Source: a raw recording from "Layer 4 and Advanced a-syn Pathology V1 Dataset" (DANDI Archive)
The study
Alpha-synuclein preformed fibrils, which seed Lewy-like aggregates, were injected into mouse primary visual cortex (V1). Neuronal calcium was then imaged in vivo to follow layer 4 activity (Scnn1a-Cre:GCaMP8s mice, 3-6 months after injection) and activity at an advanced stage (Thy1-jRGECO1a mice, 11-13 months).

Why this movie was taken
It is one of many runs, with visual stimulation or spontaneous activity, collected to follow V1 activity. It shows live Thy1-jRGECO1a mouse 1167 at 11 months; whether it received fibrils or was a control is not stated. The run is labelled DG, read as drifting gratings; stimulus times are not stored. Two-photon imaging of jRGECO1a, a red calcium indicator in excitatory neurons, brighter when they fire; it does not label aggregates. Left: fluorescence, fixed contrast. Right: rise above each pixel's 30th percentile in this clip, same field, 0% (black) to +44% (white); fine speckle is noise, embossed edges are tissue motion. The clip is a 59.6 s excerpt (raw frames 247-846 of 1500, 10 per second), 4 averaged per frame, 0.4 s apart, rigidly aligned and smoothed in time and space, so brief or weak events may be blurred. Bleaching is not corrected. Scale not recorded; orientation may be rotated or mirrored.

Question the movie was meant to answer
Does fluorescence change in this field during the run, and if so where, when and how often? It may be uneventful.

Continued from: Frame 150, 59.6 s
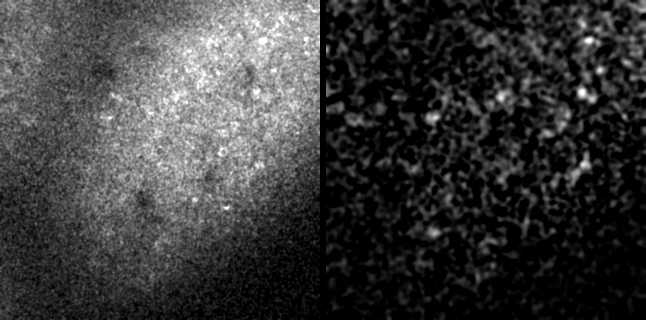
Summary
Excitatory V1 neurons carry jRGECO1a, which brightens as spikes admit calcium. In other Thy1-jRGECO1a mice it recovers with a half-time of only about 0.11-0.18 s (PMC6181368), so rises lasting more than about a second imply continued firing, or movement. The field is mostly neuropil with few cell bodies to outline, so active profiles could be dendrites, axons or small parts of somata.

Scattered profiles brighten for about one to three seconds throughout the minute, and several sites recur. A profile beside the upper dark patch rises about seven times (peaks near 5.6, 11.6, 26.0, 32.0, 42.0, 46.4 and 58.8 s). One at the band's upper corner has five clear rises (7.2, 28.0, 32.0, 39.2 and 50.4 s). Two upper-band neighbours light up together at 2.0-3.2 and again at 56.0-56.8 s.

A faint brightening of the whole field also repeats every 4.0 s, from about 0.8 to 56.8 s. It is nearly equal in the dim corner and in tissue, so it is added light and not calcium. Other grating runs carry the same rhythm and the spontaneous runs examined do not, so it is probably stray light tied to the stimulus cycle. Separately, the neuropil swings by about 5-14% (highest at 9.2 s, lowest near 18.0 and 54.0 s), from shared activity or changes in depth.

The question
The movie answers it largely. Fluorescence does change: about 65 compact rises exceed a strict noise limit, roughly one per second somewhere in the field, mostly in the bright band with some in the dim flank, and no equally strong compact dips appear. Their typical duration is about 1.6 s. This is a count of rises, not of spike bursts, since refocusing can mimic one and weaker events are missed. The best evidence is the recurrent corner profile and the mid-band profile from 26.4 s, which flares beside steadier bright points.

Compact rises are not detectably locked to the four-second cycle, and which part of it carries the grating is unknown. No field-wide volley is proven, although the 8.4-10.0 s neuropil rise is a candidate. Without treatment information, nothing can be tied to synuclein pathology.

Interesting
1. The lower-edge bright point is steady from about 19 to 42 s, then mostly faint from 43 to 57 s, as it partly was at 10-18 s, while its neighbour holds up much better. It is probably a lysosomal or lipofuscin inclusion moving out of focus, not a bursting neurite. I am fairly confident that it does not report firing, less so of its identity. Spectral imaging and a z-stack would test this.

2. The site beside the upper dark patch recurs most often. It could be one process firing intermittently, but the surrounding texture is slightly more alike during its rises than chance predicts, so a revisited depth is possible; the other recurrent sites I tested show no such match. My confidence in firing is moderate. Volumetric imaging with an inert second fluorophore would separate these.

3. The light step may serve as a stimulus clock for runs that stored no times. I am confident of its rhythm and spread, but not of which stimulus phase it marks. Recording the screen with a photodiode, with running and pupil size, would allow the slower neuropil swings to be assigned to gratings, arousal or movement.

